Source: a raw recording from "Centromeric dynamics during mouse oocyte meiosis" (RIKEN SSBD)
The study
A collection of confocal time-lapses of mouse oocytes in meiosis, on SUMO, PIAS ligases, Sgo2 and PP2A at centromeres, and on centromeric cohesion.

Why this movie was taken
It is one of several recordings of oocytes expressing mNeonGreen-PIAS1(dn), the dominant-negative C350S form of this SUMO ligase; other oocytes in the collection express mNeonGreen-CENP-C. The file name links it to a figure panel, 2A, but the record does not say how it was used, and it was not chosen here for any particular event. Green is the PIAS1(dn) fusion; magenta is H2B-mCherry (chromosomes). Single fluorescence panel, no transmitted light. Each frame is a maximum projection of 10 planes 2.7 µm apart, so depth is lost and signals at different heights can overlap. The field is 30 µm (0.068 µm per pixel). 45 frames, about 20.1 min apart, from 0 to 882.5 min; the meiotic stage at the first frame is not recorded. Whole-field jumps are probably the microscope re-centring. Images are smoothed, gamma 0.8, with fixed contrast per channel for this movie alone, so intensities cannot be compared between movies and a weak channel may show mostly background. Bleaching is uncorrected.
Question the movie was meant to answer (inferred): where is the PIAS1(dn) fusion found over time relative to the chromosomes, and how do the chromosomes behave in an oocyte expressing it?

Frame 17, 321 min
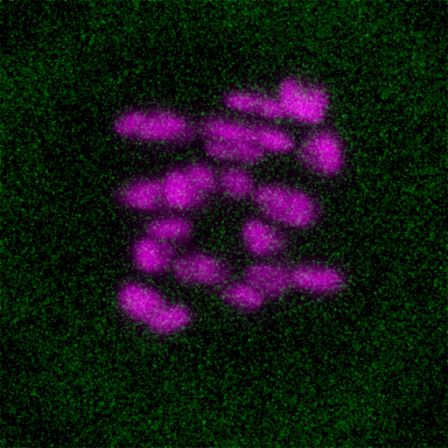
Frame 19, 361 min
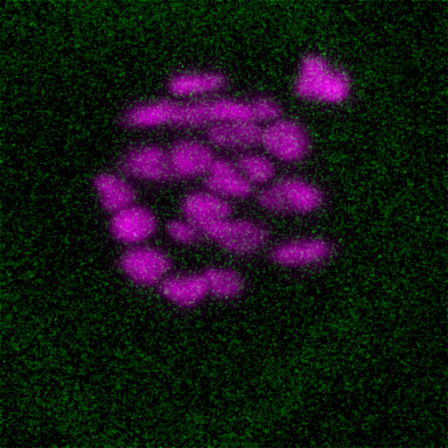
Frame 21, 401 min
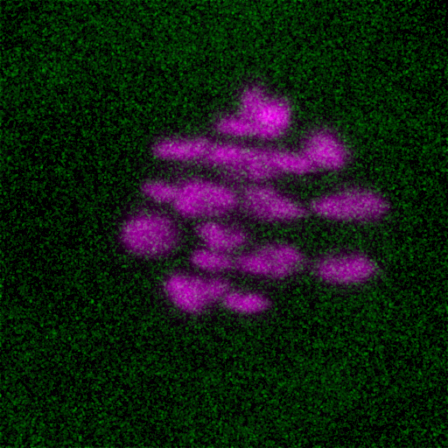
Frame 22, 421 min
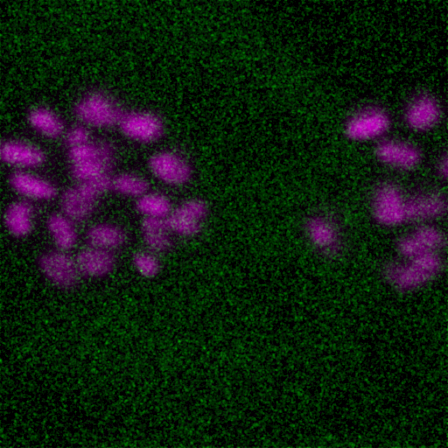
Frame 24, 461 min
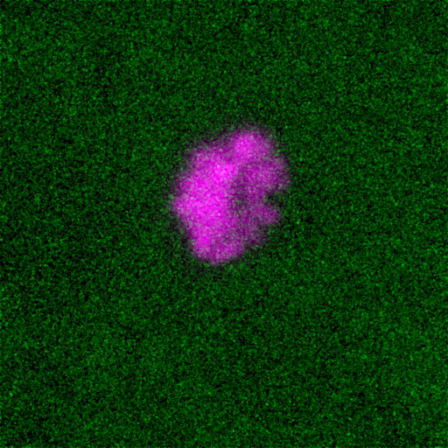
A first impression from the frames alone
Anaphase I begins from a widely scattered set, with no tight plate recorded. Seen: at 401 min the bivalents still span about 18 µm along the axis on which they part by 421 min, and one interval earlier the set was about 16 µm, so it was widening. Established: the oocyte checkpoint responds only weakly to a few misaligned chromosomes (PMC3898714). Inference: separase was released while many bivalents were off the equator, or a plate formed and dissolved within 20 min, or 401 min is already the first minutes of an asynchronous anaphase. Two other fusion-expressing oocytes and a CENP-C oocyte gathered to about 10 µm, so this is not a constant effect of the fusion.

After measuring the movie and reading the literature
A loose or tilted chromosome set before division
In one mouse egg out of four whose first division was recorded, the chromosomes stayed spread out in a way that a tilted view only partly explains, but the flattened images cannot show whether division really began before they had lined up.

What cannot be tested comes first: depth, attachment and separase timing are not in these files, so the first reader's cause, separase release while many bivalents were off the equator, is neither shown nor excluded.

What is seen. In this one oocyte (L30) the bivalents span 16.2 µm along the axis of parting at 401 min (17.7 full mask) and 14.4 µm across, and by 421 min two sets are present. The set was not widening in the last interval: 17.2 then 16.2 µm, a fall at three thresholds. About 20 co-oriented bivalents remain at 401 min, so separation had not obviously begun. At no in-plane angle is the set narrower than 13.6 µm in the preceding 80 min.

In four other oocytes with a recorded anaphase I, the narrowest width just before is 7.3 µm (PIASdn L12), 9.9 (PIASdn L31), 9.5 (CENP-C L18) and 14.2 (PIASdn L33). L33 shows round, evenly spaced bivalents, apparently a plate viewed end-on. None of the four clearly repeats the finding.

Every image is a maximum projection, which could produce much of the width. L12 passes from a rosette to a plate 7.5 µm wide in three frames by turning. At a tilt of 35-40 degrees, frame 21 needs a true thickness of 9.1-9.7 µm, like L18 and L31. That sum is generous to tilt.

Several measurements go against tilt as the whole answer. Bivalents stay elongated in the image plane. Their centres spread as far along the axis (13.7 µm) as across it (12.9), more than a moderately tilted flat disc gives. There is no brightness gradient along the axis. The outline taper is significant in one frame only, and simulation shows that test has little power. At 421 min the left daughter set keeps about 4-7 µm of axial depth at any plausible tilt, and one chromosome trails. A loose plate, a cup-shaped daughter set or asynchronous movement would each fit (inference).

The best reading is an obliquely viewed plate that was also looser than in three of the four other oocytes, at about 55%. Truly scattered entry into anaphase I stands at about one in four. A role for the fusion is untested; two of the three other fusion-expressing oocytes gather tightly, and only one control anaphase was seen.

Anaphase I despite a few misaligned bivalents is already known in mouse oocytes (PMC3898714); PMC3220673 argues for a stricter checkpoint. The source paper was not found. Raw z-stacks at 381-421 min would settle most of this.

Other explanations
A. Anaphase I triggered with many bivalents truly off the equator (about 25%). For: no narrower view over the last 80 min; centre spread at frame 21; deep daughter set and a trailing chromosome at frame 22. Against: part of the width can be tilt; attachment and depth untested; the spread did not grow in the last interval.
B. A loose, bioriented plate with little tilt, within normal variation (about 12%). For: co-oriented, stretched bivalents; L31 is also fairly loose (9.0-12.0 µm). Against: exceeds the narrowest width in L12, L31 and L18.
C. A tight plate formed and separated between 401 and 421 min (about 4%). Not excluded by sampling; the 1 µm fall in the last interval is far from a plate.
D. 401 min is already early asynchronous anaphase (about 4%). Against: 20 peaks and intact elongated bivalents; frame 20 is at least as wide.
E. An effect of the fusion (within A or B): untested. Two of the three other fusion-expressing oocytes gather tightly, and only one CENP-C anaphase was seen.
Projection is a live cause of the width. Splicing, saturation, edge clipping or gamma are not: saturated fraction 0.000 and no edge contact at frames 17-21; result holds after undoing gamma and at three thresholds.

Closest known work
PMC3898714 (opened, passages), the nearest: states that meiosis I is unaffected by rare achiasmatic or misaligned bivalents and that the checkpoint response to a few is weak, giving rise to the notion of a threshold of congressed chromosomes. Its reference list includes papers titled as showing anaphase predicted by attachment but not alignment, and lack of response to unaligned chromosomes (not opened). It also reports segregation without prior congression under Cdc20 R132A, and in Mlh1/Rec8-TEV oocytes. Same: anaphase I without full congression. Differs: few chromosomes, or strong perturbation. Left as new only if depth were proved: a whole loose set of bivalents entering anaphase I.
PMC3220673 (opened, passages): argues for a robust oocyte checkpoint and a critical mass of about 8 kinetochores. Speaks against wide unattached scatter.
PMC2082075 (opened, passages): polar body extrusion around 8-9 h after germinal vesicle breakdown; timing only.
PMC11496499 (opening only, a check, not opened): mouse oocyte Aurora-B SUMO-site mutant with alignment defects.
PMC5222697 (abstract, a check, not opened): SUMO/PIAS (GEI-17) network in chromosome congression in C. elegans oocytes.

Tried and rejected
Outline-taper test for tilt: significant only at frame 21, and simulation shows too little power. Segmentation misses some bivalents and splits others. Brightness gradient along the axis as a depth cue: null, no positive control. Per-object sharpness versus x: no clear gradient. Bivalent foreshortening against edge-on L12: its plate is too merged to segment, 8 objects. Smoothed green channel as a spindle outline: too noisy to give the tilt. Dropped from the first draft: the claim that tilt covers nearly all of the width.

